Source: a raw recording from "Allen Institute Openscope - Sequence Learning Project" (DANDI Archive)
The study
Head-fixed mice on a running wheel passively watch three 2 s greyscale natural movie clips (A, B, C) while two-photon microscopy images four visual cortical areas at two depths each. The project asks whether cortical neurons come to predict a learned sequence, and whether this is common to several areas.

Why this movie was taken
It is one of many recordings, not chosen for its content. It shows primary visual cortex (V1), 161 µm deep, in an awake male mouse (690567, 144 days; Cux2-CreERT2;Camk2a-tTA;Ai93), 63 min into a training session, in the random-order block after 500 A-B-C repeats; one earlier training session is on record. GCaMP6f in upper-layer excitatory neurons brightens when a cell fires. Left: fluorescence. Right: same field as dF/F against each pixel's median in this clip, 0% (black) to +73% (white); flickering speckle is noise. 142 frames over 59.32 s, about 0.42 s apart, each averaging 4 raw frames; 1.19 µm per pixel; motion-corrected, smoothed. Stimuli change every 2 s from 0.8 s; grey starts at 8.8, 12.8, 14.8, 24.8, 30.8, 36.8 and 38.8 s. Running: about 16-22 cm/s at 3-12 s, 56-62 at 30-39 s, otherwise 0-5 (3 s means).

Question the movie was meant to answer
Which cells, if any, change in brightness, when, and is this related to clip, grey screen or running?

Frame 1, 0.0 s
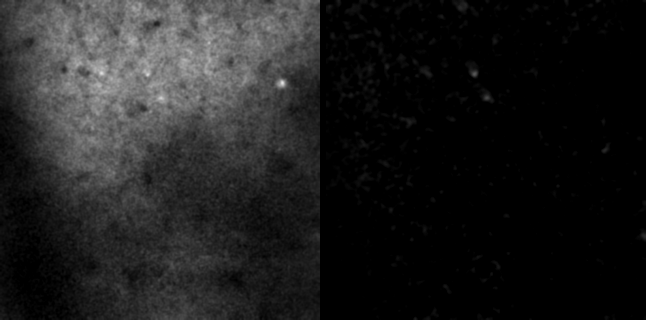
The filmed tissue is upper layer 2/3 of V1, where excitatory pyramidal neurons sit in a dense neuropil of dendrites and axons. These neurons combine visual input relayed from the thalamus, largely through layer 4, with local recurrent and feedback signals, and in other work their firing is also modulated by running and arousal. Spikes open voltage-gated calcium channels; GCaMP6f binds the entering calcium and brightens quickly, then fades over several hundred milliseconds or more, so each 0.42 s frame reports recent firing rather than single spikes. After 500 ordered A-B-C repeats, the random block can separate responses to a clip itself from effects of expectation, although one minute offers few repeats.

At this moment the population is mostly quiet, with the mouse still or barely moving. Two small spots in the well-lit neuropil are modestly above their own medians and match faint bright points in the fluorescence, so they are probably two weakly active cells or processes, perhaps decaying from earlier firing. The brightest soma-like spot shows no comparable rise: it has high resting fluorescence, possibly from strong indicator expression, rather than a burst now. Dark gaps are probably vessels or unlabelled cell bodies. The dimmer region may lie under a vessel, so weak activity there could be missed.

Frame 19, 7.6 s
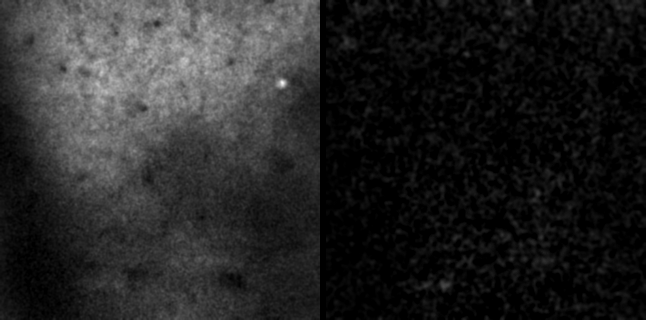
Individual layer 2/3 neurons fire in brief, scattered bursts while most of the population stays quiet, as is typical of sparse coding in this layer. The two weak spots are gone by 1.3 s, but one returns at 2.1 s; both times clip A had been on for about 1.2-1.3 s. In the same clip a cell at the field's edge is bright at 1.3-1.7 s, and a different soma flares strongly at 2.1 s, falls from 2.5 s and is back at baseline by 3.8 s. Other cells light at 3.4 s, 0.6 s into clip C. Two more, far apart, are bright at 5.0 s and dark by 5.5 s; one lies in the dim region, so clear activity there is detectable. Another lights at 6.7 s, late in the second full A.

The 5.0 s pair appears about 0.2 s after A begins, so it could be an onset response or the tail of the previous clip. The strong flare came before most of the running, and running brings no sustained recruitment. The faint diffuse rise near 3.4 and 7.2 s comes early in both C presentations and is spread over the whole field, so stray light from the screen is a likelier source than neuropil firing. With one or two occurrences each, tuning remains unproven.

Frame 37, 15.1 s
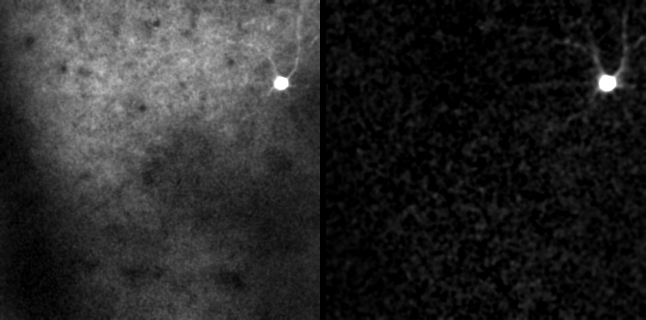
The neuron with the high resting fluorescence, silent until now, fires strongly, probably in a burst. Near its median at 13.9 s, its soma starts to rise at 14.3 s, about 1.5 s into continuous grey. By 14.7 s it is at the top of the dF/F scale and calcium fills its dendrites, which are already weaker at 15.1 s. Back-propagating spikes opening dendritic calcium channels would explain this, perhaps with dendritic spikes; the frames are too slow to show direction. Its bright baseline therefore belongs to a cell that can still respond. Running has largely stopped, so neither clip onset nor running readily explains the burst. Spontaneous recurrent drive or an internal signal is possible; expectation is untestable from one event.

Elsewhere, some sparse firing now repeats at fixed moments of a clip. The edge cell that was bright at 1.3-1.7 s lights again at 11.4 s, 0.6 s into the next A but one, and the cell of 12.6 s, late in that clip, is the one that lit at 6.7 s, late in the previous A. Such timing suggests tuning to scenes within A, still on few repeats. Two other cells are lit at 8.8 s, just as clip C ends. Running during grey at 10.1 s recruits no clear cells.

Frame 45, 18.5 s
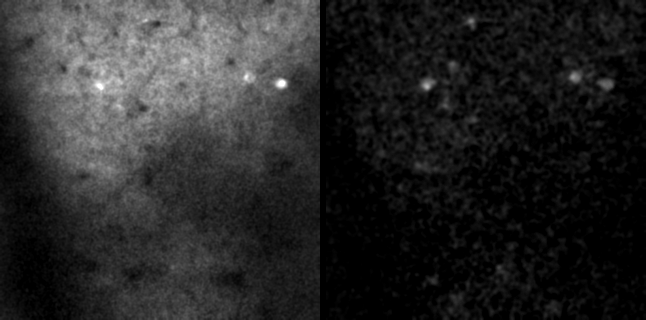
The strongly active neuron is clearing its calcium, and its compartments recover at very different rates. Its dendrites fade almost completely within about 0.4 s, while the soma stays near the top of the scale until about 16.8 s, then declines steadily and is still above its median at 18.5 s. Thin dendrites have more membrane per volume, so pumps probably clear them faster, and their weaker signal also reaches noise sooner. The slow somatic tail probably reflects a large calcium load, perhaps prolonged by strong GCaMP buffering; continued spiking is not excluded.

Sparse firing continues elsewhere. Two cells brighten by 16.4 s, still in grey. After clip C starts at 16.8 s, one cell lights at 17.2 s, 0.4 s in; it also lit at 3.4 s, 0.6 s into an earlier C. Another lights in the dim region at 18.1 s, and two clear cells plus fainter spots at 18.5 s, late in the clip. The most active of these also fired at 8.8 s, as the previous C ended. These repeats, with the mouse at rest, point to responses to particular scenes of C, though each rests on two events.

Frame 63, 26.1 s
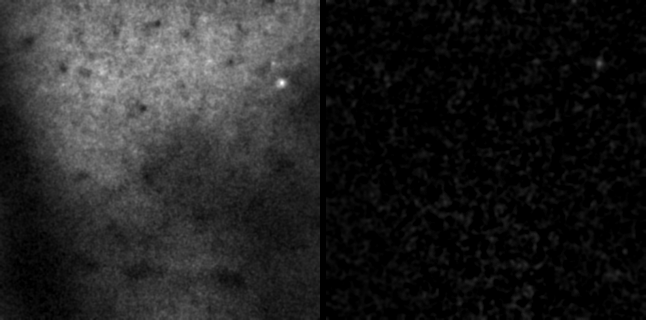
The same small group of layer 2/3 neurons fires again, strengthening the evidence for time-locked responses to clip C. The cell that lit strongly at 18.5 s, 1.7 s into C and persisting to 18.9 s, is bright again at 24.8 s, just as the next C ends; it had also fired at 8.8 s as an earlier C ended. Weaker partners return with it, one already faintly active at 23.6 s, while a fourth cell from 18.5 s stays silent. The mouse is barely moving, so shared tuning to a late scene of C is a good explanation, and recurrent coupling could also contribute.

A cell at the field's corner fires at 19.8-20.6 s, peaking 1.4 s into clip B, and again at 23.6-24.4 s in mid C, so it is not specific to one clip. Another lights at 21.9 s, 1.1 s into clip A. The high-baseline neuron has nearly recovered by 19.8 s. In grey at 26.1 s, the group is quiet; only one small, weak spot remains.

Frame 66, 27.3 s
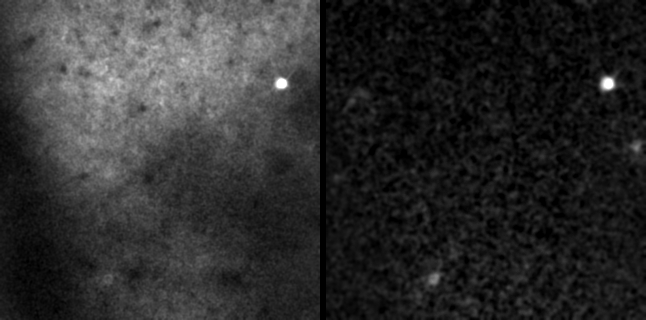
The neuron with the high resting fluorescence bursts again and repeats its earlier sequence. Its soma and proximal dendrites brighten modestly by 26.5 s; by 26.9 s the soma is at the top of the scale and calcium fills both main dendrites and their branches, then the dendrites nearly vanish by 27.3 s while the soma stays saturated. The weak spot at 26.1 s lies along one of these dendrites, so it may have been a local dendritic signal before the burst, though a crossing process is possible.

The rise begins in grey, before clip B at 26.8 s, with the mouse barely moving. That clip cannot have started the burst, though it could have added to it. Both large bursts of this cell began in grey, which suggests internal or recurrent drive, but two events are few.

About 0.5 s into B, two other cells brighten weakly; the one at the field's edge also lit at 19.4 s, 0.6 s into the previous B, which hints at tuning to that moment. A faint diffuse rise spreads over the whole field, as it did during the previous B, so light from the screen reaching the detector is a likelier cause than neuropil firing.

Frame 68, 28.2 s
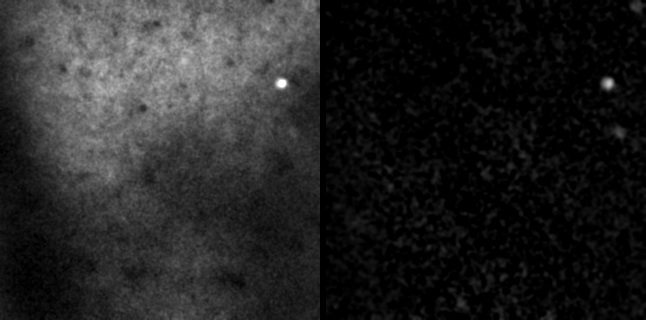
The high-baseline neuron is already clearing calcium from its second burst, sooner than after the first. Its soma is still very bright at 27.8 s but falls to a mid-level by 28.2 s, about 1.3 s after reaching the top of the scale; after the first burst it was still near the top at that delay. A smaller calcium load or an earlier end to spiking would explain this. The ongoing clip B evidently does not keep the cell strongly active.

Other cells take brief turns during the clip. The lower of the two weak cells fades by 27.8 s, while the one at the field's edge stays lit, then drops out by 28.2 s. A different weak spot then appears near the bright soma, possibly another cell responding to a later scene.

The diffuse rise persists at 27.8 s and collapses by 28.2 s with the clip still playing. Its spread over the whole field and its recurrence with B favour a change in screen light over a neuropil response.

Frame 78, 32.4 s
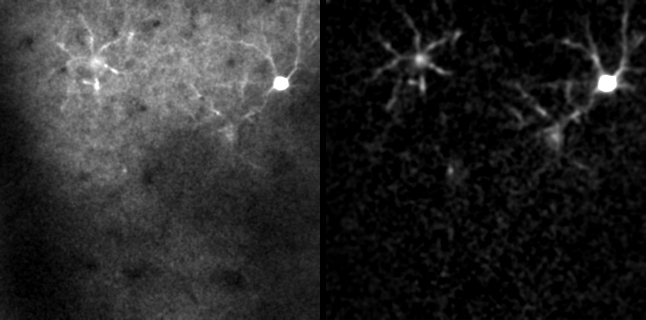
Branched cells now fill with calcium in two short volleys as grey and fast running coincide, unlike anything during the slower run. The high-baseline cell, nearly back at rest by 30.3 s, starts its third event at 31.1 s, 0.3 s into grey, and a distant cell's radiating processes light in the same frame. Both arbors fade at 32.0 s, the distant cell's almost completely, then surge together at 32.4 s, when the distant cell's centre is bright and a third arbor near the bright cell lights for the first time.

Rising, falling and rising again within a frame or two suggests shared synaptic drive onto pyramidal neurons. Off-target astrocytes are less likely, because in other work their running-evoked calcium is slow and first appears seconds after running starts [PMC10290529]. Clearer processes than centre in the first volley could mean dendritic activity or a soma slightly out of focus. Running cannot explain the bright cell's first two events, which also began in grey at rest.

Before this, small somata again follow clip C: several light near 29.4 s, 0.6 s in, one of them right beside the bright soma, and the cell that fired as the three previous C clips ended is strong again at 30.7 s. The corner cell, bright at 30.3 s, is dark in grey by 31.1 s.

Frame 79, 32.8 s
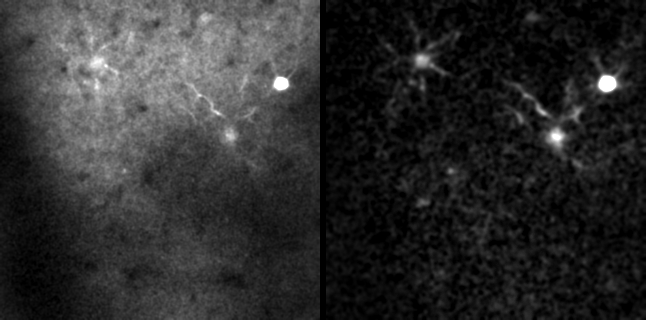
The second volley is ending in two cells while the neighbour is still climbing, so a shared trigger is followed by separate timing. The high-baseline cell loses most of its dendritic calcium within 0.4 s while its soma stays saturated, as in its earlier bursts. In the distant star-shaped cell the processes fall to about half while the centre holds. In the neighbour the soma roughly doubles, becoming a compact bright spot, and the dendrites brighten a little further.

The neighbour therefore peaks about 0.4 s after the other two arbors. Common input reaching a less excitable cell, or coupling between the cells, could produce this delay; one event cannot separate them. The rapid loss from processes in the other two cells favours thin pyramidal dendrites over astrocytes.

The mouse is running fast and grey is only now giving way to clip A, so that clip cannot have started these events. Small somata stay mostly quiet, apart from a few weak spots.

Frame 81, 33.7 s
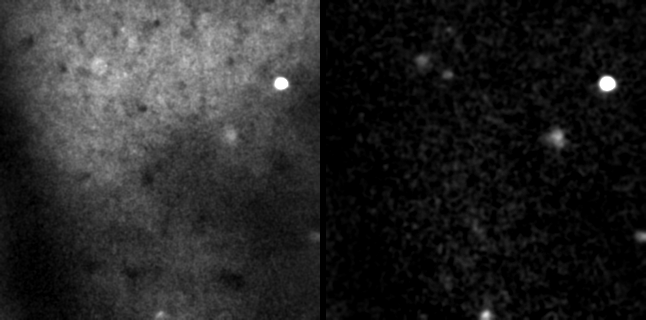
All three branched cells lose calcium from their processes almost together while their centres clear slowly, the same order the high-baseline cell showed after its earlier bursts. By 33.2 s the bright and distant cells' branches are near baseline, and the neighbour's follow one frame later. The centres of the neighbour and the distant cell decline gradually and are still above rest at 33.7 s, and the high-baseline soma stays saturated. This is what thin dendrites and bulkier somata should do once firing stops, so all three are probably pyramidal neurons. Running continues, so speed alone does not sustain this activity.

Meanwhile clip A drives small cells at familiar moments. A ring-shaped soma in the dim region lights about 0.4 s in, as it did 0.2 s into A at 5.0 s, and is dark by 33.7 s. Two cells at the field's edges are then bright, 0.9 s into the clip, the same phase at which both were lit at 1.7 s. They fire at these moments whether the mouse is nearly still or running fast, so visual drive is the best explanation.

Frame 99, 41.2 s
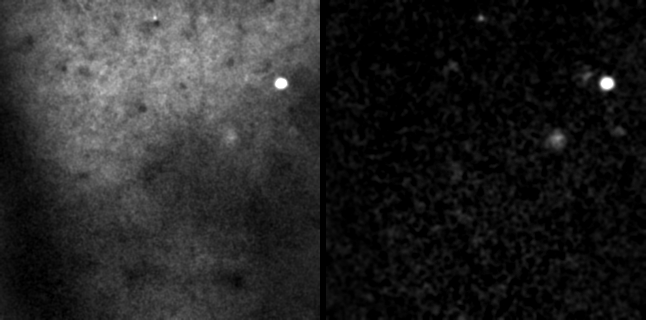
The high-baseline neuron fires a fourth burst, and its neighbour again follows it. The bright soma has decayed to a mid-level by 37.0 s, then saturates at 37.4 s, 0.6 s into grey, and its dendrites stay lit to 38.3 s. All four bursts therefore begin in grey. Their delays vary from about 0.3 to 1.7 s and the first grey period brought none, so absence of a clip may permit firing rather than trigger it.

The neighbour, near baseline until 37.4 s, is clearly rising at 38.7 s as the bright cell's dendrites fade. It peaks at 39.1 s with its whole arbor lit; the arbor is nearly dark by 40.0 s while the soma decays slowly. Clear rise and peak come about 1.3 and 1.7 s after the bright cell's onset, the same delays as in the previous event, which suggests shared input with different excitability or some coupling. The distant cell stays silent, so neither running nor grey recruits the whole trio each time.

During fast running, clip A plays twice and the same edge cells fire at the same moments of each, at 33.7 and 35.3-35.8 s and at 34.1 and 36.2 s. At 41.2 s, 0.4 s into C, weak spots include two that also lit at 29.4 s, 0.6 s into the previous C.

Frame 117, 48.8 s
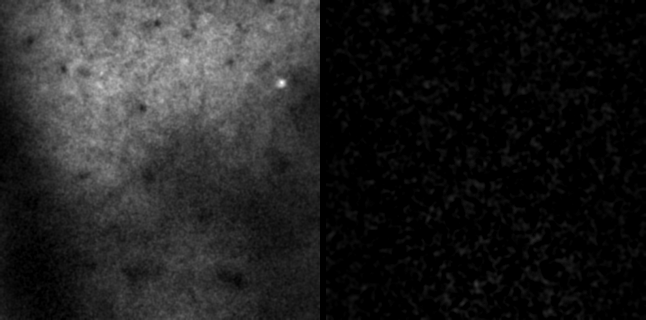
The high-baseline neuron and its neighbour have stopped strong firing and are clearing calcium, leaving the population almost silent. The neighbour is nearly at baseline by 43.8 s; the high-baseline soma dims steadily, with a half-time near 1 s, is faint at 45.0 s and recovers by 46.3 s. Recovery over several seconds is slow for GCaMP6f, so a large calcium load, strong indicator buffering or a little residual firing is probable. Its dendrites stay dark throughout, which argues against another burst.

Clips run without a break from 40.8 s and the mouse is nearly still, yet no new large burst appears. The long somatic tail makes one unlikely to have been missed. This fits the earlier association of bursts with grey, although it does not show that clips suppress them.

Other cells respond sparsely, some at familiar moments. The edge cell that fired 1.4 s into A at 36.2 s does so again at 44.2 s, now at rest. Small spots light at the field's edge at 45.0 s, about 0.2 s into B, and a few weak cells at 47.5 s, 0.7 s into C, one of which also lit early in C at 3.4, 17.2 and 29.4 s. All are dark by 48.8 s.

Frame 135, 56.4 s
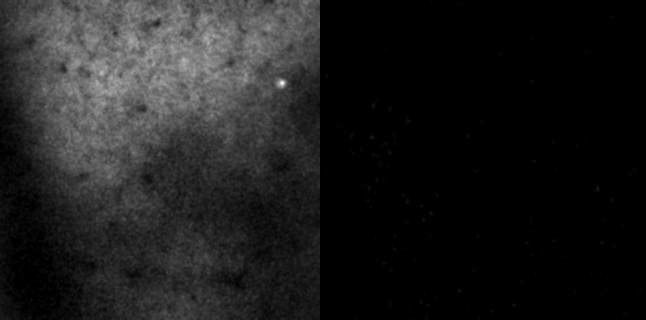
Under continuous clips the population stays sparse, but it replays parts of the same sequence each time clip A returns. Three cells are bright at 50.1 s, 1.3 s into A, and dark by 51.3 s. By then, 0.5 s into a second A, another set is lit: a round soma in the well-lit neuropil, a weak ring-shaped soma in the dim region and a stronger cell at the field's edge. At 52.2 s, 1.4 s into this A, two of the three cells from 50.1 s return. In a third A the strong edge cell fires again at 55.5 s, 0.7 s in, and one of the later cells at 56.0 s. Each set thus marks its own moment in the clip, with the mouse at rest, as expected if different scenes drive different neurons. Some cells fail on some repeats, as is common in visual cortex.

During clip B between these, a cell at the lower edge fires at 53.4 s, 0.6 s in. Activity has nearly stopped by 56.4 s. A faint diffuse rise during B and the below-median field late in A probably follow screen brightness rather than firing.

The high-baseline neuron remains silent without grey, as the grey association would predict. However, it was also silent for the first 14 s despite grey at 8.8 s, so this is weak support.

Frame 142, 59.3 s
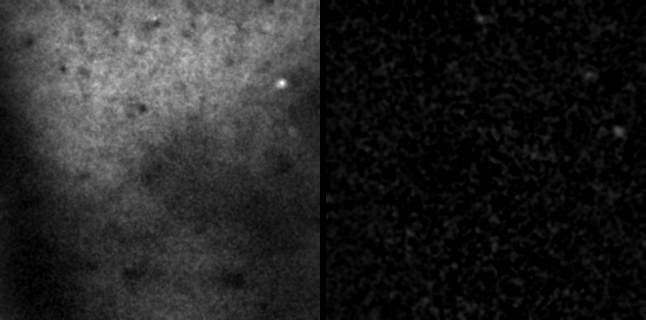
Layer 2/3 ends the minute as it spent most of it, with brief, weak firing in a few scattered neurons during clips. A ring-shaped soma is faintly active at 56.8 s. At 57.6 s, 0.8 s into clip B, the lower-edge cell that fired at 53.4 s, 0.6 s into the previous B, is lit again. At 58.9 s a small cell in the dim region brightens with short processes, then sinks into noise by 59.3 s, suggesting a small calcium load. Because clip C began only 0.1 s earlier, its firing more likely belongs to the end of B. The weak spots at 59.3 s, about 0.5 s into C, sit where spots appeared at 41.2 s, 0.4 s into the previous but one C, so they are probably early responses to that clip. The background recovers from its 56.4 s dip during B, as in earlier B clips, so screen light is likelier than a neuropil response.

The high-baseline neuron stays at rest with no grey and little running. Across the minute, its four bursts all began in grey, at rest and during running, while many small cells fired repeatedly at a fixed moment of one clip. Clip tuning is therefore well supported; running modulation and expectation remain unproven.

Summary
Layer 2/3 pyramidal neurons combine visual, recurrent and state signals; GCaMP6f reports their firing as calcium entry. Most cells here stayed silent, with brief activity typical of sparse coding. Small somata fired mainly during clips, and many returned at the same moment of the same clip.

One neuron with high resting fluorescence dominated. It was silent until about 14 s, then had large calcium events starting at 14.3, 26.5, 31.1 and 37.4 s. Calcium filled soma and dendrites, then left the dendrites within about 0.4-0.9 s of their peak, while the soma took seconds. Thin dendrites probably clear calcium faster and lose their weaker signal into noise sooner.

During fast running in grey, two more branched cells, probably pyramidal, joined it (31.1-33.7 s). The bright and distant cells lit in two short volleys, 31.1-31.6 and 32.4 s, and the nearer one lit only in the second; only the nearer returned, peaking at 39.1 s. From 40.8 s clips ran without grey, the mouse was nearly still, and no large burst followed. By 46.3 s the dominant neuron was at rest, and sparse firing continued to the end.

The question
Largely answered. Many small somata are related to clip. With the listed clip order, one edge cell fired 1.3-1.8 s into A in 8 of 10 full presentations (15-78% dF/F, against 2% or less at that phase of any other clip or grey); another fired 0.5-1.0 s into A in 7 of 10. One cell fired at the end of C in 5 of 7, another about 0.5 s into C in 6 of 7, and a lower-edge cell about 0.6-0.9 s into B in 3 of 5. With the branched cells left out, activity patterns at the same moment of the same clip were more alike than those of different clips (shuffled labels, p < 0.001). The first three cells fire at the same clip moments in the same field three days earlier and one day later. In other work, V1 neurons likewise answer repeated movies in sparse, precisely timed episodes [PMC8397750].

Grey is the best correlate for the bright neuron: all four bursts began in grey, in four of five grey episodes (about 1% chance if burst times are shifted around the clip). This pattern was noticed afterwards, but its only burst in the earlier recording also began in grey, and the later recording, with neither grey nor running, has none. Running is not required (14.3, 26.5 s). The two partners appeared only in fast running with grey, so the factors overlap. The two A presentations during fast running gave the strongest mean response of ten, a hint of running gain. Expectation remains untested. The faint field-wide changes follow the clips as a mostly additive offset, so they are probably screen light rather than neuropil.

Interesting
1. Different small cells mark successive moments of A: edge cells near 0.7 s, then others near 1.3 s, in several repeats. A temporal code for scenes is likely. Confidence is high for the recurrence and moderate for scene tuning, because gaze was not shown. Test: align all session trials by clip and by eye position, and compare ordered with random blocks for expectation.

2. The near neighbour lagged the bright neuron in two episodes by the same delay, about 1.3 s to a clear rise and 1.7 s to peak. Shared input with different excitability, or coupling, could explain this. Confidence is low with two events. Test: lagged correlations over the session, then single-cell photostimulation or paired recording.

3. The bright neuron bursts in grey and combines high resting fluorescence with somatic tails lasting seconds. Release from suppression by clips, or intrinsic bursting, could explain the timing; strong GCaMP buffering, altered cell health or prolonged firing could explain the tail. The grey link is moderate, the slow tail is clear, and its cause is not. Test: count bursts against every grey period of the session, and record the cell electrically during imaging.

